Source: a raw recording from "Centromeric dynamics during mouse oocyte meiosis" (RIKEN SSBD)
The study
The collection holds confocal time-lapses of mouse oocytes in meiosis, concerned with SUMO, PIAS ligases, Sgo2 and PP2A at centromeres, and with centromeric cohesion.

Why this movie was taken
It is one of several recordings of oocytes expressing Sgo2-SunTag, apparently made to follow this protein in living oocytes. No drug or other treatment is stated for this cell. Left panel: fluorescence, a maximum projection of 10 planes 2.5 µm apart; green is Sgo2-SunTag, magenta is H2B-mCherry (chromosomes). Right panel: transmitted light, middle plane only. There are 141 frames about 2.1 min apart, from 0 to 293.9 min; 0.085 µm per pixel, field 30 µm. The meiotic stage at the first frame is not recorded. Depth is lost in the projection, and the wide plane spacing can miss small objects. Images are smoothed, gamma 0.8, with one fixed contrast per channel, so a weak channel can show mostly background. Bleaching is uncorrected, so fading need not mean loss of protein. Two frames are missing and black. Jumps of the whole field are probably the microscope re-centring. The recording was not chosen for its content and may be uneventful.

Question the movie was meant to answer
Where is Sgo2 relative to the chromosomes, and do its signal and the chromosome arrangement change over time?

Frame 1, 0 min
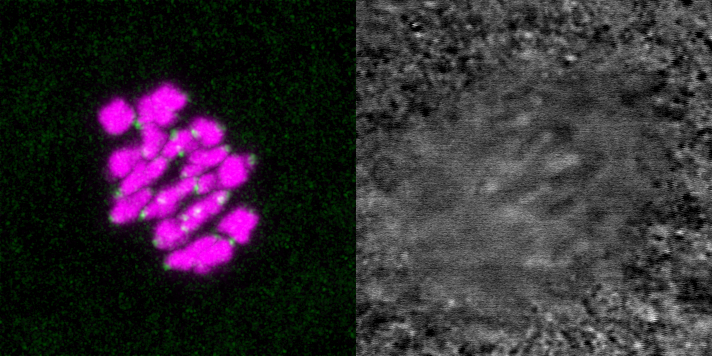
This is a mouse oocyte in meiosis, probably in meiosis I, with its chromosomes held on a spindle. Before anaphase I, each of the 20 bivalents consists of two homologous chromosomes linked by crossovers and by cohesin along their arms. Mouse centromeres lie almost at the chromosome ends, so a bivalent under tension stretches with its two centromere pairs facing opposite poles. Separase then cuts arm cohesin and the homologues part. In earlier work, Sgo2 recruited PP2A to centromeres, keeping the cohesin Rec8 dephosphorylated and uncut so that sister chromatids stay together until meiosis II. Sgo2-SunTag reports where this protector sits, and H2B-mCherry shows the chromosomes.

The chromosomes are already condensed and gathered in a broad, loose band. Many are elongated and lie roughly parallel across it, and Sgo2 forms small foci, many at their tips. That fits bivalents pulled toward two poles, in late prometaphase or metaphase I, with Sgo2 concentrated at centromeres. Foci that appear mid-chromosome may be centromeres of overlapping bivalents, since depth is projected. Rounder bodies are probably bivalents seen end-on or not yet stretched. The granule-poor cytoplasm around the chromosomes in transmitted light fits a spindle that excludes organelles, though microtubules are unlabelled. No separation of homologues is visible.

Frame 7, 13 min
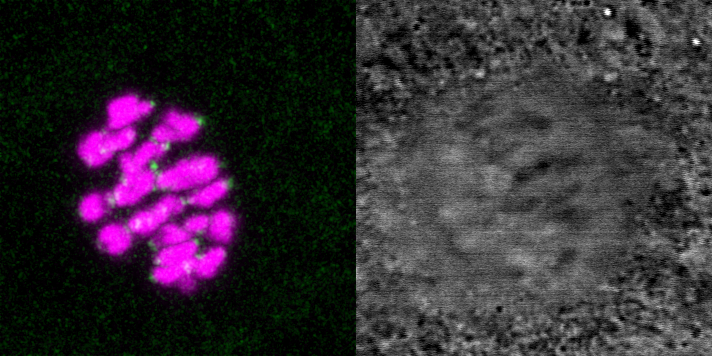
The bivalents are still jostling along the spindle without settling into a tight plate, which favours prometaphase I over a settled metaphase. Over 13 minutes neighbours change their spacing and overlap from frame to frame, and some stay offset toward one side of the band. Yet their long axes remain roughly parallel, so the probable spindle axis has held steady. Microtubules pulling and pushing unequally on the two ends of each bivalent could cause this shuffling; in other mouse oocyte studies, stable kinetochore attachments form slowly, over hours. Some apparent rearrangement may just be chromosomes changing depth.

Sgo2 remains in small foci, many at chromosome tips. At 4 and 6 min one focus sits just beyond the DNA edge, at the outward-facing end of its chromosome, as expected if a centromere is being drawn poleward. No lasting gain or loss of Sgo2 stands out from the flicker, and no two sets of homologues move apart, so anaphase I has not begun.

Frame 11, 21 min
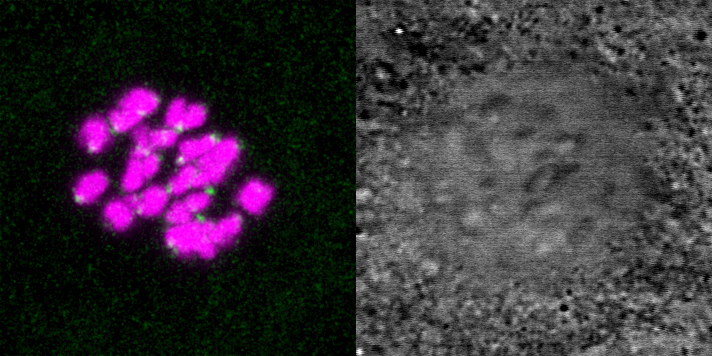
The oocyte still has not balanced all its bivalents on the spindle, and one is shifting back and forth at the band's margin along the probable spindle axis. This compact chromosome already stood slightly apart at 2–4 min, overlapped its neighbours by 13 and 15 min, is clear of them again by 17 min, and by 21 min lies 2–3 µm farther out than at 13 min. Several rounded bodies also lie offset on the opposite side, so imbalance exists toward both poles. The likely cause is unequal pulling, with both centromere pairs attached mainly to one pole or one attachment lost. Their rounded shape fits low tension, though an end-on view would look similar. Premature separation of one homologue cannot be excluded, but most bivalents remain elongated and central, so this is not anaphase I.

Sgo2 stays in small foci, still often at chromosome tips, including the outer edge of one offset body at 21 min. Individual foci brighten and dim without a sustained trend. This strengthens the reading of prometaphase I.

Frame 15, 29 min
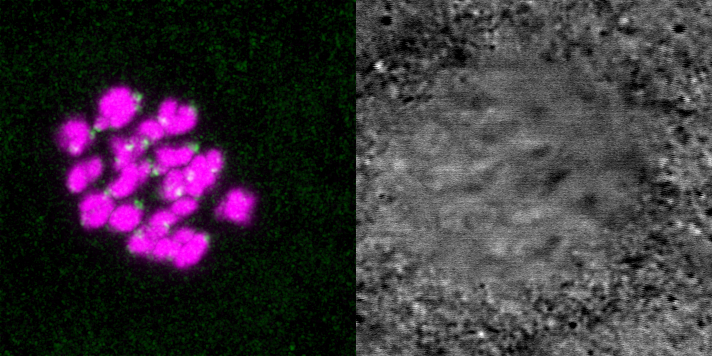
The oocyte still has unbalanced bivalents, but at least one now looks properly stretched between the poles. The outermost compact chromosome remains separate from the band throughout these 8 minutes, neither rejoining it nor clearly moving farther out, so its displacement seems to have stalled. Sgo2 appears over its face at 27 min, which suits a tilted or end-on chromosome.

At one end of the band, a large bivalent carries Sgo2 at two opposite ends. By 29 min its poleward-facing end has narrowed into a thin chromatin extension with Sgo2 at the tip. Spindle pulling on one centromere pair probably draws out the nearby chromatin, although that focus could belong to the adjacent chromosome. An offset body on the opposite side also turns two-lobed, which fits an intact bivalent better than a lone homologue.

Elsewhere bivalents shift and overlap differently, and Sgo2 foci persist without a clear trend. Homologues have not separated, so prometaphase I still fits.

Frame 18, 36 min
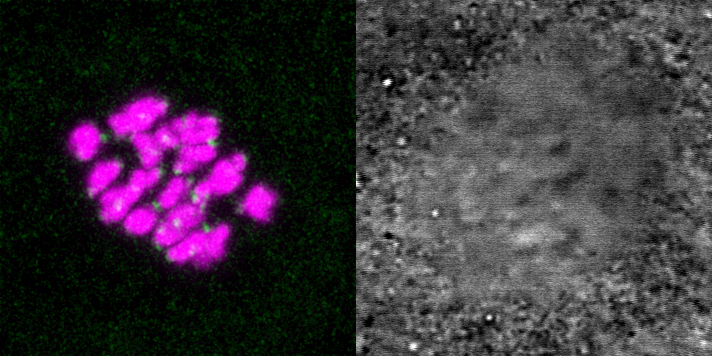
The spindle keeps pulling on individual bivalents without aligning them, and the stretching comes and goes. The bivalent with the drawn-out end becomes a clear teardrop at 31 min, with Sgo2 at its narrow tip and more at its opposite end. By 36 min it is a broader rod without that thin extension, so local tension probably eased, or it rotated in depth. As the neighbouring chromosome separates from it at 34 min, a faint focus stays at the tip, favouring ownership by this bivalent. The earlier two-lobed body also becomes one elongated chromosome, supporting an intact bivalent.

The stalled outlier turns angular, and by 34 min carries Sgo2 at a corner facing the band. That suggests an inward pull on a centromere, but it has not rejoined the others. On the opposite side, another body now stands clearer of its neighbours.

One Sgo2 focus brightens at 34 min without persisting. Homologues remain unseparated, so the cell is still probably in prometaphase I.

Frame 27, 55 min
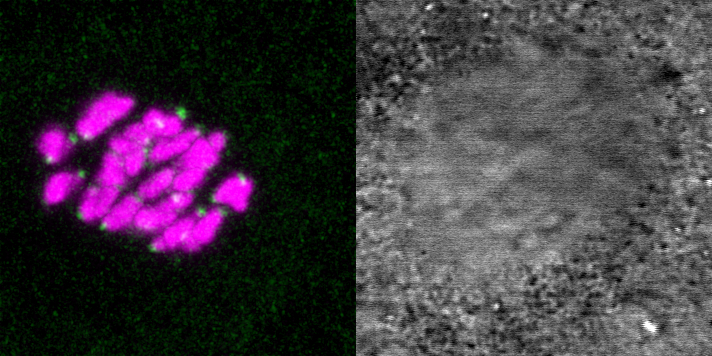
The spindle is bringing the central bivalents into better order while leaving a few behind. By 55 min the central chromosomes lie more nearly side by side, with straighter, more parallel long axes. Several carry Sgo2 at or just beyond their outward-facing tips, toward both poles. That fits more bivalents with centromere pairs pulled in opposite directions. The foci are easier to see there, away from overlapping DNA, so this need not mean more Sgo2.

The earlier outlier draws slightly nearer its neighbours and by 55 min shows Sgo2 at an outer corner and toward the band, suggesting opposing pulls. On the opposite side, the round body stays out and a second body moves farther out, with Sgo2 beyond its inward end.

At 48–50 min a slender chromosome segment extends from the end bivalent toward the round body, then merges back into a thick rod. This could be transient stretching or an overlapping bivalent, but not lasting homologue separation. Late prometaphase I remains likely.

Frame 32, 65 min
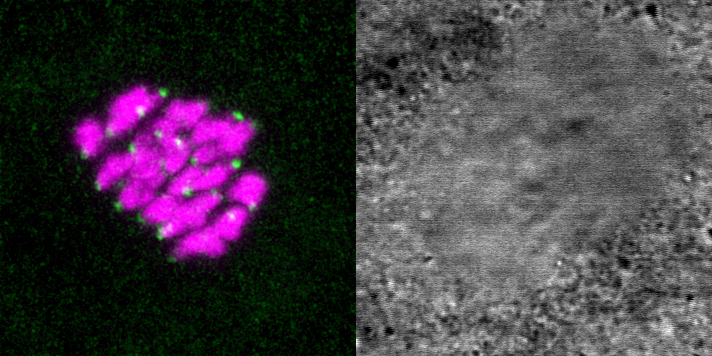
The spindle is now drawing the stragglers back toward the band, so the bivalents are closer to a single plate. The second offset body moves inward roughly 2 µm relative to its neighbours and is flush with the band's edge by 61–63 min. By 65 min it is elongated, with Sgo2 at its outward tip as well as near its inward end. The round body and the outlier on the opposite side also come nearer but remain at the margin and compact. Inward movement from both sides suggests that opposing pulls are becoming more equal, probably as attachments are corrected.

The end bivalent shows Sgo2 at both ends from 59 min onward, as expected for centromere pairs facing opposite poles. Its narrow end reaches the round body at 61 min, then pulls back clear. By 65 min several Sgo2 foci sit at or beyond tips along both faces of the band. Two look bright, but they have not lasted long enough to show Sgo2 gain. Homologues remain together, consistent with late prometaphase I approaching metaphase.

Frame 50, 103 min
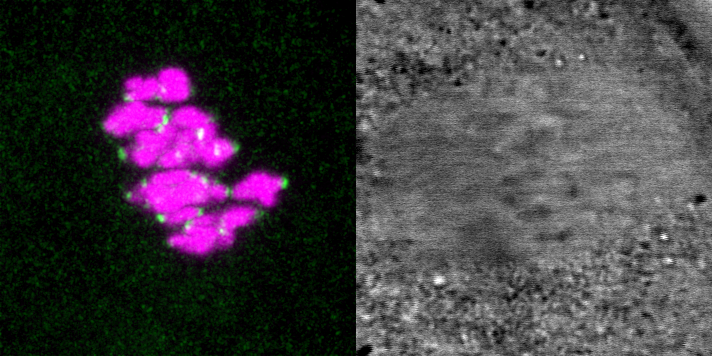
The oocyte assembles its bivalents into a recognisable metaphase I plate, then partly loses that order, while its centromeres gain Sgo2. The round straggler meets its neighbour by 84 min and joins the band by 90 min. By 92–97 min the plate is much narrower along the spindle axis, about 9–10 µm, and many Sgo2 foci line its two faces, as expected when most centromere pairs are pulled toward opposite poles. A turn of the plate edge-on would exaggerate this narrowing.

From about 75 min the brightest Sgo2 foci outshine those of the first half hour, by roughly 1.4-fold on average for 86–103 min, while H2B hardly changes. More protector is probably being loaded; in fixed wild-type mouse oocytes centromeric Sgo2 also rises from early to late prometaphase I [PMC12436617]. The diffuse background rises too, so accumulating reporter may contribute.

One body already projects from a face at 97 min. By 103 min the chromosome axes have swung, gaps have opened, and it protrudes a few micrometres, with Sgo2 at its outer tip and another focus at its junction with the plate, so it is probably a bivalent pulled off balance; a parted homologue cannot be excluded. The others have not separated into two sets.

Transmitted light shows faint spindle-like striations and, from 97 min, probably the cell edge coming into view; this could be spindle migration or a turn.

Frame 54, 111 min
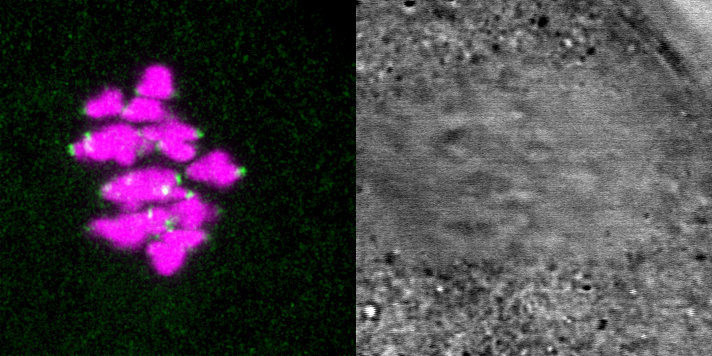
The spindle restores some order among the bivalents but has not returned the oocyte to the compact plate of 97 min. From 107 min many chromosomes again lie lengthwise along the probable spindle axis, with Sgo2 at outward-facing tips on both sides, some on narrow chromatin extensions at 109 min. They remain staggered, so alignment and tension are still uneven.

The protruding body rounds up at 105–109 min, but a faint strand of DNA extends from it toward an Sgo2 focus nearer the plate at 107 min. By 111 min it is a teardrop with Sgo2 at its outward tip, and its inner end again lies within the band's margin. This favours an intact bivalent being drawn back in, although rotation could contribute.

Central bivalents still span the band, so this is not anaphase I. The Sgo2 foci hold their raised brightness, and the chromosome-associated total is now about 1.4 times that of the first quarter hour, so the gain outlasts the loss of the compact plate. The cell edge and chromosomes shift together, giving no support for further spindle migration here.

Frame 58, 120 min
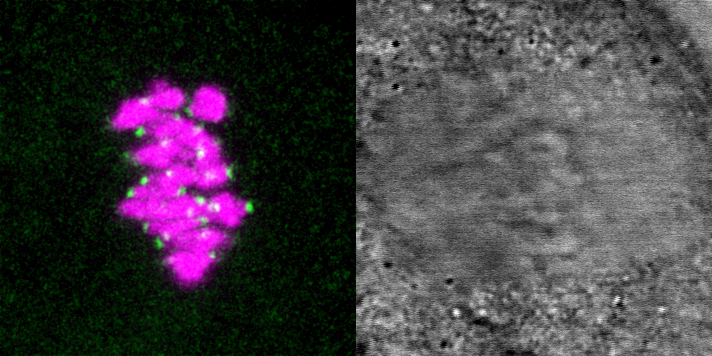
The spindle pulls the oocyte's bivalents back toward a plate, and the protruding one rejoins. At 113 min this bivalent is rounded and clear of the band, with Sgo2 at its outward tip and a fainter focus in the gap on its inner side. By 118 min it touches its neighbours, and by 120 min it lies at the plate's margin with the outer focus still in place. Two foci facing opposite ways support an intact bivalent regaining balanced tension, although the inner focus could belong to a neighbour.

The band shortens along the probable spindle axis from about 14 to 11 µm, and its gaps largely close by 120 min; some turning may contribute, because chromosome axes also change. At the plate's end, a round body carries Sgo2 on two opposing sides at 113–118 min, also suggesting bipolar pulling, yet it remains offset at 120 min. Homologues stay together, and Sgo2 holds its raised level without a further clear step, so the cell is again approaching metaphase I.

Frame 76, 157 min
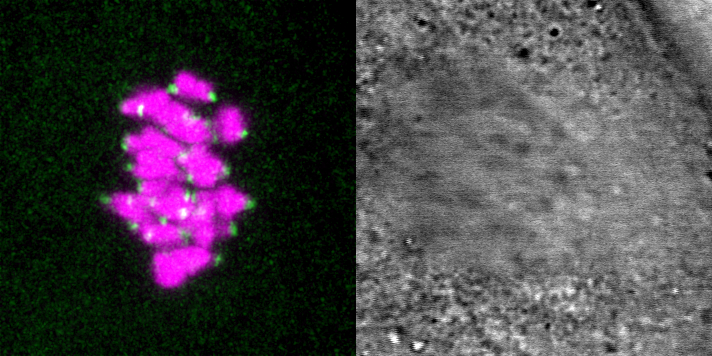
The oocyte briefly achieves near-metaphase alignment, then loses it again, as its centromeres go on gaining Sgo2. At 126 min parallel bivalents form a compact plate, with Sgo2 foci along both faces, as expected when most centromere pairs are pulled toward opposite poles. One bivalent is the exception: probably the one that rejoined at 120 min, it already projects about 3 µm at 126 min and about 4 µm by 139 min, with Sgo2 still at its leading tip. Faint foci behind it could mark its other centromere pair, favouring an unbalanced bivalent, although a parted homologue remains possible.

A tapered chromosome tip with Sgo2 also protrudes from the opposite face at 139 min. From 145 min gaps open and bodies near the plate's ends stand apart; the first outlier then eases partly inward, while a round body stays offset. Probably some attachments remain unequal, though rotation may add to the disorder.

At 157 min a bivalent at one end carries Sgo2 at both ends, and central chromosomes still bridge the band, so there is no anaphase I. Chromosome-associated Sgo2 has climbed to about 1.7 times its starting level while H2B has hardly risen. Some of the climb within this interval may come from foci overlapping less as the plate loosens.

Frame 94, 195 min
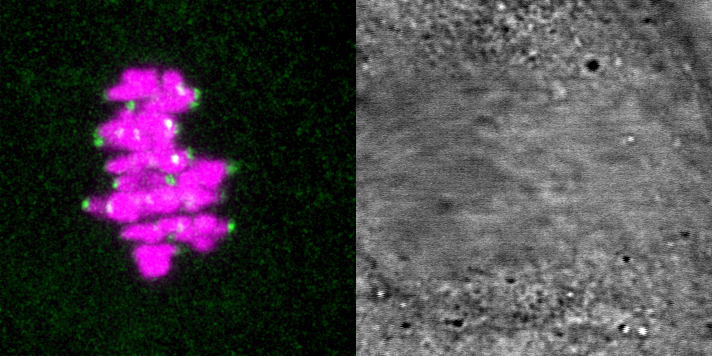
The spindle now has most bivalents under opposing pulls, but it still holds them at different positions along its axis. The round body left offset at 157 min touches its neighbours by 164 min and merges into the plate's end by 176 min, without having to be a parted homologue. From 170 min chromosomes lie as nearly parallel rods with tapered ends, and Sgo2 caps many outward tips on both faces, as expected for centromere pairs drawn toward opposite poles. At 195 min one tip has thinned into a faint chromatin extension with Sgo2 at its end, probably pericentromeric DNA yielding to that pull.

The plate stays stepped: around its middle, some bivalents project toward one pole. A lobe near one end stands nearly clear at 189 min, then meets its neighbours again by 195 min, suggesting residual imbalance or rotation. Central rods still span the band, Sgo2 shows no sustained change, and anaphase I has not begun. The spindle region has not approached the cell edge.

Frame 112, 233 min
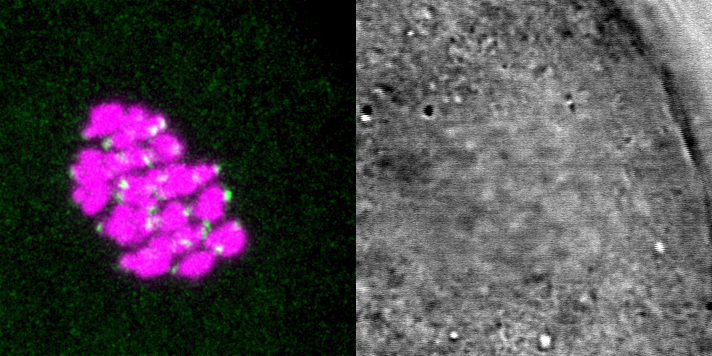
The spindle and its bivalents appear to turn together, and the alignment under tension again fails to last. From 202 min the plate slants while its chromosomes' long axes tip the opposite way; by 220 min the probable spindle axis points more toward the nearest cell edge. Gaps and rounder bodies mark the turn at 208–214 min. At 220–227 min the bivalents are again parallel and tapered, with Sgo2 at tips on both faces, fitting renewed opposing pulls. The plate remains stepped: its two halves sit displaced toward opposite poles.

By 233 min many bodies look round and separated, with more Sgo2 foci between them. Such a quick change probably reflects tilting in depth, perhaps with some loss of tension. Elongated bivalents persist and no two sets part, so anaphase I has not begun. Sgo2 brightness shows no sustained change.

The cell edge now lies roughly 2 µm nearer the chromosomes than at 195 min. This could be early spindle migration, but a turning oocyte would look similar.

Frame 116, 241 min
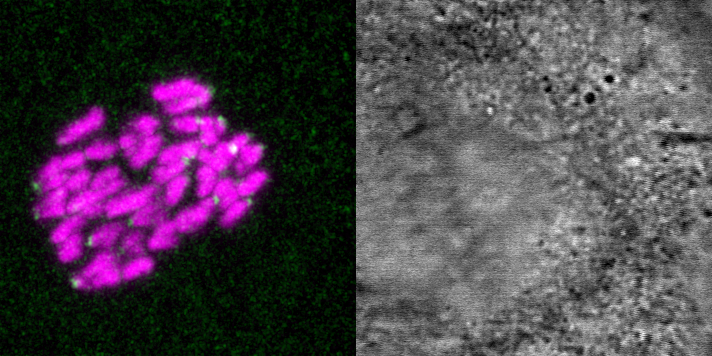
The oocyte now appears to enter anaphase I: bivalents that had stayed intact begin to come apart into homologues. At 235–237 min they are again parallel and tapered, with Sgo2 capping tips on both faces, so the rounding at 233 min was probably mostly tilt. By 239 min the mass breaks into more numerous, slimmer rods. By 241 min gaps open within it and its length along the spindle axis has grown from about 12–13 µm at 237 min to about 20 µm.

Separase has probably been activated and cut arm cohesin, letting homologues follow their centromeres poleward. The plate's stagger blurs the two sets, and central rods still bridge them, so separation is just starting or uneven. Rotation alone would not readily produce so many slender bodies within about 4 minutes.

Sgo2 remains at several outward tips, as expected if it protects centromeric cohesin, but it is already falling. Its chromosome-associated signal is about a quarter lower at 237 min than at 235 min, when the bivalents still look joined, and about a third lower by 239–241 min, with the remaining foci mostly dimmer. Depth and orientation could account for part of this, because H2B also dims slightly as the bodies thin.

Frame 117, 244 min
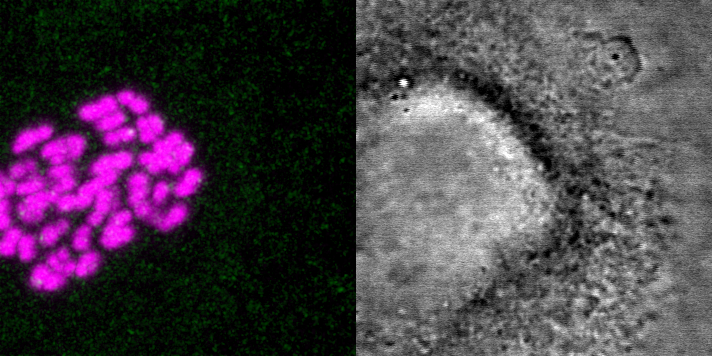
The oocyte's bivalents continue to come apart, strengthening the case for anaphase I. Longer rods give way to many short bodies with clear gaps, several of them two-lobed or notched. These are probably separated homologues whose sister arms splay once arm cohesin is cut, while their centromeres stay joined. The two sets remain poorly resolved: bodies still fill the middle, and one side leaves the field, so poleward distance cannot be judged.

Sgo2 drops further, from several tip-capping foci to a few weak ones, leaving roughly 30% of the signal at 235 min, while H2B stays bright. Bleaching is unlikely to be this abrupt, and focus alone is a poor explanation with the chromosomes well imaged, so Sgo2 is probably leaving centromeres or being degraded. In other work most endogenous Sgo2 is displaced from pericentromeric chromatin at meiosis I exit [PMC12436617]. Whether centromeric cohesin remains protected cannot be seen here.

Transmitted light now shows a smooth domed spindle region rimmed by granules and probably the cell edge beyond, but the re-centring or a focus change could reveal these without spindle migration.

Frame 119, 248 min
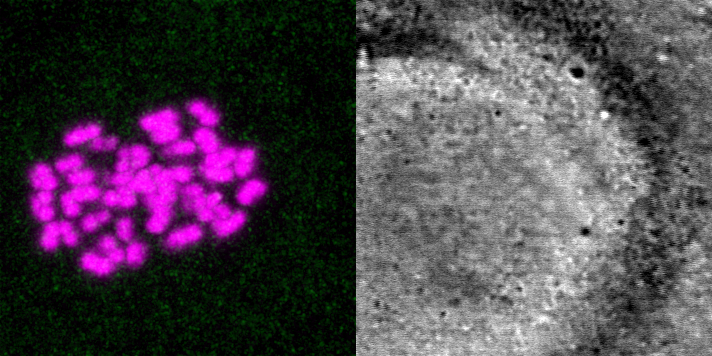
The oocyte has lost the links between most of its homologues but has not yet sorted them into two clear polar groups. With the whole set back in view at 248 min, roughly thirty bodies can be told apart, more than 20 intact bivalents would give, which strengthens the reading that arm cohesin has been cut. Many are short and two-lobed, as expected for homologues whose sister chromatids still hold together at their centromeres, though the joins themselves are not resolved.

The set still spans about 20 µm, no longer than at 241 min, and a branched cluster fills its middle. Poleward movement is therefore slow or uneven, or the spindle is tilted so that projection stacks the two sets. True lagging homologues are possible.

Sgo2 falls into background, its last weak foci gone by 248 min while H2B stays bright. The persistence favours real loss from centromeres, but any small residual pool that protects cohesin could be undetectable. In transmitted light a rounded, dark-rimmed outline now surrounds the chromosome region and stands farther out from it than at 244 min. It could be an early polar body bulge seen face-on, but the oocyte's cap at another focus would look similar.

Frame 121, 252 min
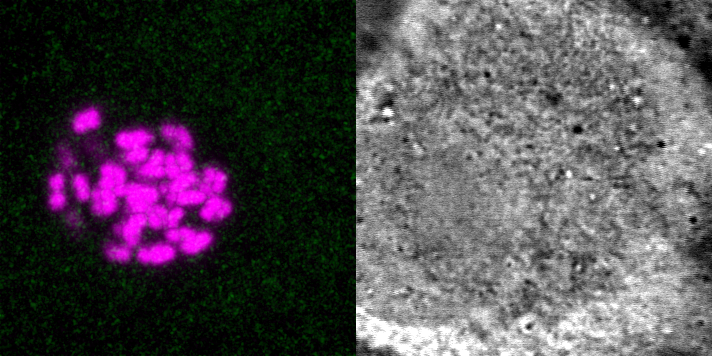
The oocyte's homologues still seem to be in anaphase I, and those on one side of the set are now probably passing out of the imaged depth. Several bodies there dim at 250 min, and by 252 min only faint traces and three bright bodies remain on that side, while the rest keep strong H2B. Condensed chromosomes would not shed H2B this fast, so the shortening from about 20 to 15 µm is not regrouping or recoil.

Because one side fades first, the two sides probably lie at different depths, supporting the earlier idea of a tilted spindle with overlapping sets. Anaphase movement along depth could contribute, but the abrupt change in cytoplasmic texture in transmitted light suggests a turn or focus shift.

The remaining bodies are still short and often two-lobed, consistent with joined sister chromatids. Sgo2 stays at background even on well-imaged chromosomes, which further favours genuine loss from centromeres. The rounded outline in transmitted light now nearly fills the field around this set, but without a second set or a furrow in view it cannot be told whether it is a polar body or the oocyte itself.

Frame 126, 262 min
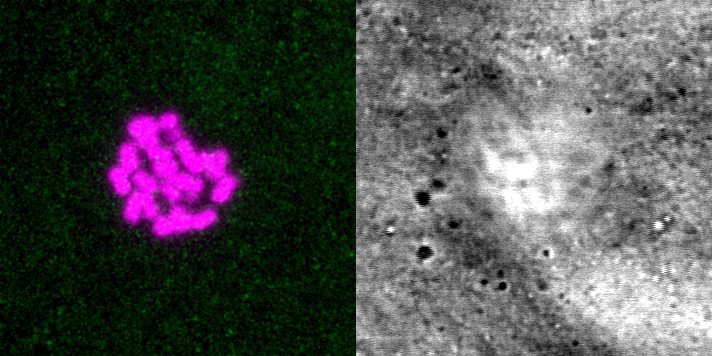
The oocyte has most likely finished moving its homologues apart, and one polar set is now seen nearly along the spindle axis. The fading side is gone by 256 min, its last faint body visible at 254 min. About twenty short, often two-lobed bodies remain in a rosette roughly 11 µm across, close to the 20 expected for one complete set with sister chromatids still joined. The other set probably lies outside the imaged depth. Stacked sets therefore explain the crowded middle at 244–248 min better than lagging homologues do.

From 256 min these chromosomes keep nearly the same neighbours while gaps narrow slightly, quite unlike the earlier jostling. This suggests late anaphase or telophase I, with the set drawn together near its pole. Sgo2 remains undetectable, so no centromeric recovery is visible yet.

Transmitted light shifts abruptly from a smooth, probably spindle-filled area near the cell edge at 254 min to a bright textured zone, probably a different depth. Polar body formation, and whether this set stays in the egg, remain unresolved.

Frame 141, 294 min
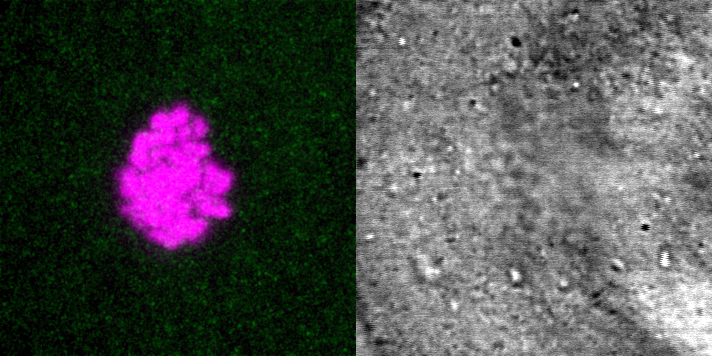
The oocyte draws this homologue set into one tight cluster, as expected in telophase I when the spindle's pull focuses chromosomes near a pole, and the cluster then begins to loosen. Most of the packing happens quickly: gaps shrink by 269 min and are nearly gone by 273–275 min. From about 280 min the trend reverses: the projected area grows by about 20% by 294 min, from about 66 to 79 µm², the cluster lengthens from about 11 to 12 µm, and thin clefts between chromosomes show again. This could be an early step toward meiosis II prometaphase, although tilting would also enlarge the outline. Individual lobes persist, so the chromosomes have not visibly decondensed into a smooth nucleus. Mouse oocytes normally enter meiosis II without interphase, which fits, although no meiosis II plate has formed.

Sgo2 remains undetectable on well-imaged chromosomes to the end. In other work Sgo2 is recruited back at high levels as oocytes progress into metaphase II [PMC12436617], so reloading may come later or lie below detection here.

The textured zone in transmitted light fades and dark boundaries appear around the region, but they cannot be identified as a cleavage furrow. Polar body extrusion and the fate of this set remain unresolved.

